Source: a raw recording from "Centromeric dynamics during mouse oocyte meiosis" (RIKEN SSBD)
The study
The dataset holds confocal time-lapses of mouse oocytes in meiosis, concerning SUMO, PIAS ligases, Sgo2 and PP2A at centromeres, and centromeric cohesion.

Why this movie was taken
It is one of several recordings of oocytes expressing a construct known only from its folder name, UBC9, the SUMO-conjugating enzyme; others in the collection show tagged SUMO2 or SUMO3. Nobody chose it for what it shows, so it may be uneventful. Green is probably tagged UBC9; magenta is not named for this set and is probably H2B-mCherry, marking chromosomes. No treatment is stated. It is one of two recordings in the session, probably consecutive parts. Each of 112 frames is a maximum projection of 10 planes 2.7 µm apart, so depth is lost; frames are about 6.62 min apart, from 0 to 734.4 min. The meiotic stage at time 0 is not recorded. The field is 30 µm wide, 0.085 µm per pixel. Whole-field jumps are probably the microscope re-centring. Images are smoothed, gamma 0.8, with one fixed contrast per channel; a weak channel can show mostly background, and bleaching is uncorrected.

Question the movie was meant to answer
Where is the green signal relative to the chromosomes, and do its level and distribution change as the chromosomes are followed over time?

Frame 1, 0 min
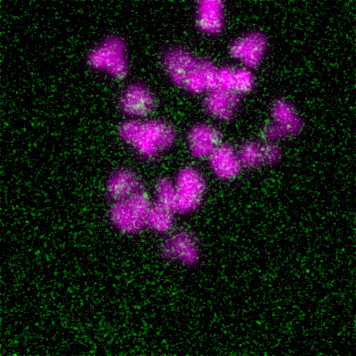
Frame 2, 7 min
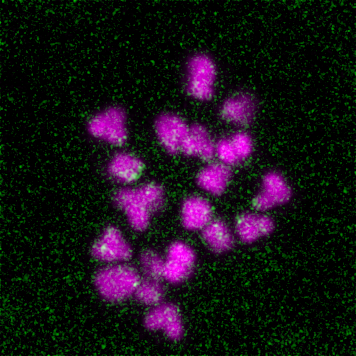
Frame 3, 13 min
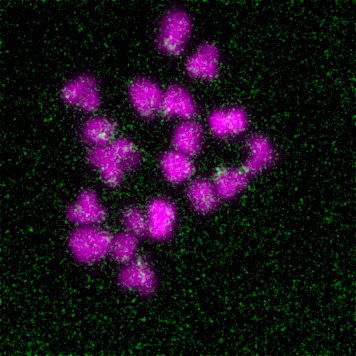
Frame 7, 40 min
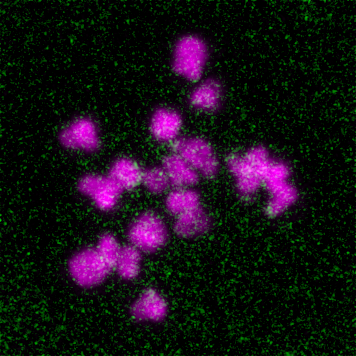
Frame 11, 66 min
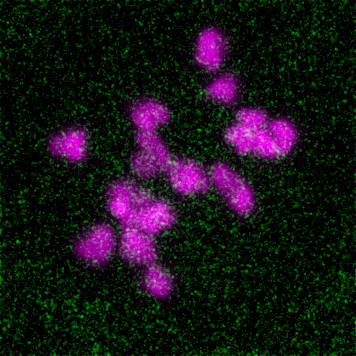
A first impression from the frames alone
UBC9 foci appear on chromosomes twice and disappear before each alignment. Seen: about 28 chromosomal foci at 7 min fall to four or five by about 60 min and are nearly absent on congressed and metaphase bivalents. Signal returns after anaphase I as a bright rim from about 609 min and foci at 635-681 min, then is lost by 688 min. The cytoplasmic pool keeps rising overall, so shortage of protein cannot explain either loss, and H2B does not follow. Inference: chromosome residence is regulated by cell-cycle or attachment state and resets between divisions. Known: SUMO2/3 is reported at centromeres in mouse oocytes (PMC4616058), but an E2 that is visibly retained only in two windows could mark when substrates are being modified. Rising cytoplasmic background and overlap may hide weak foci in between.

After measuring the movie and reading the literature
SUMO enzyme fades from oocyte chromosomes, partly returns
In three mouse egg precursors the chromosomal signal of the SUMO-attaching enzyme UBC9 faded during early meiosis; it rose again around the first division in two of them and was nearly all lost at the start of the second division in only one, where the way the images were flattened may exaggerate the change.

The claim that tagged UBC9 marks mouse oocyte chromosomes in two windows and leaves before each alignment does not hold as a general pattern: the full sequence is seen in 1 of 3 UBC9 oocytes. The tests that would settle it (raw 3D stacks, a centromere marker, a tag-only control, spindle arrest) cannot be run on these files.

The first loss is the firm part. Early prometaphase chromosomes carry 30-44 green foci against 0-10 expected, fading to about background by frame 60. Early foci pasted into later frames are recovered 70-100% of the time through metaphase I, so rising background does not hide them. Chromosomal signal falls in 3 of 3 oocytes, with clear foci in 2. A weak chromosomal component remains at metaphase I in the main oocyte. The fade is probably the tail of nuclear UBC9 dispersing after envelope breakdown: the one recording that covers that step begins with a UBC9-rich nucleus and decays steadily for two hours. Extending this to the main oocyte is inference.

The second rise is seen in 2 of 3 oocytes. In the main movie it starts before anaphase I, earlier than the reader placed it, and follows chromosome shape far better than a diffuse halo would. Against a specific recruitment, it roughly keeps pace with the growing cytoplasmic pool.

The second loss is the weakest part. In the main movie chromosome-scale signal drops from 0.150 to 0.010 between frames 98-102 and 107-112, starting as the telophase clump spreads. In L29 the signal only halves and then persists in meiosis II; L28 has none. Maximum projection favours thick clumps: a simulation keeps about 0.45 of a four-plane signal but 0.23 of a two-plane one, so spreading alone could halve the measurement. The full drop is larger than that, and SUMO2 movie L23, with less noise, drops 5.6-fold at the same stage, so I favour a real but exaggerated loss.

SUMO2 movies support the pathway view in 1 of 2. L23 has both windows; L20 never divides and its signal only rises after the early decay, on aligned chromosomes. Alignment is therefore not a sufficient off signal; attachment, cell-cycle control and enzyme activity remain untested.

The nearest paper opened, PMC12436617, cites Ding et al. 2018, the probable source, for SUMO and PIAS maintaining pericentromeric cohesin after anaphase I. I could not read that paper or its Figure S1C. In worm oocytes UBC-9 leaves in early anaphase, nearly the opposite timing. What may be new is departure of the E2 itself at prometaphase II, resting on one oocyte.

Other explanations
1. Maximum projection plus compaction. Telophase chromosomes overlap in depth and spread ones do not; going from 4 planes to 2 halves the measured slope, to 1 quarters it. It could give most of the fall to frames 103-104. Against it as the whole story: the fine slope falls about 15-fold (0.150 to 0.010); the rise begins on well-spread bivalents at frames 76-80; in low-noise L23 retention spans only about 2.5-fold for 1 to 4 planes while the slope falls 5.6-fold. About 0.25 as the main cause of the second loss.
2. Growing cytoplasmic pool as the main cause of the second rise: for, cytoplasm-normalised value has no upward trend. It cannot explain the loss. About 0.2.
3. Rising background hides constant early foci: excluded by pasted-focus recovery for the first loss. About 0.05.
4. Bleaching of a bound early pool: against, cytoplasm rises, H2B is stable, signal returns; a non-exchanging pool is not excluded. About 0.1.
5. H2B bleed-through: L28 has similar red with slope about 0 or negative. About 0.05.
6. Diffuse spindle-zone enrichment: halo model gives at most 0.027 coarse and 0.004 fine in the main movie. About 0.05 there; it does describe L28.
7. Attachment-driven removal: not tested. In SUMO2 L20 signal builds up on aligned chromosomes (0.046 to 0.38), which argues against alignment as a sufficient off signal. About 0.15.

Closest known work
Nearest opened: PMC12436617 (passages read). Same: cites Ding et al. 2018 for the SUMO pathway and PIAS being required for pericentromeric cohesin maintenance after anaphase I in oocytes. Differs: no UBC9 imaging in the passages read. Ding et al. itself: not opened.
PMC6138424 (passages read): C. elegans oocytes, UBC-9 and GEI-17 on bivalent rings through spindle assembly, leaving in early anaphase. Same: stage-dependent E2 residence. Differs: nearly opposite timing.
PMC11496499 (passages read): fixed mouse oocytes, SUMO2/3 nuclear in the GV, co-localised with Aurora B at pre-MI, MI and MII; SUMO, not UBC9.
PMC9194678 (passages read): SUMO at pericentromeric heterochromatin and Ubc9 in nuclear speckles on transcriptional repression in maturing GV oocytes; fits a nuclear pool, earlier stage.
PMC4616058 (passages read; the reader's citation): centromeric SUMO2/3 is a discussion of prior work, not E2 imaging.
PMC4268692 (passages read): worm embryos, chromatin SUMO rises in metaphase and falls in anaphase.
What is left as new: possibly the loss of the E2 itself at prometaphase II, complete in 1 of 3 oocytes.

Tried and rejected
Mean chromosome-minus-ring excess: stays near 10 units through meiosis I and mixes in diffuse spindle-region signal. Focus counts for the second loss: pasted foci mostly missed. Coarse slope alone: replaced by a chromosome-scale slope with a halo model and a projection simulation after asking whether clumping and spreading could fake the change; it can fake part. The simulation assumes Gaussian noise, independent planes and noise estimated from already smoothed images, so its factors are approximate. The claim of an abrupt, repeated loss 'before each alignment' was dropped: 1 of 3 oocytes. The bright H2B-free body at frames 100-104 (also L29 frames 76-80) is off the chromosomes, probably a midbody remnant, and was not counted. L28 is a weak test of the second window because the field followed the polar body around frames 56-72, but frames 74-112 of its oocyte set still show no slope.

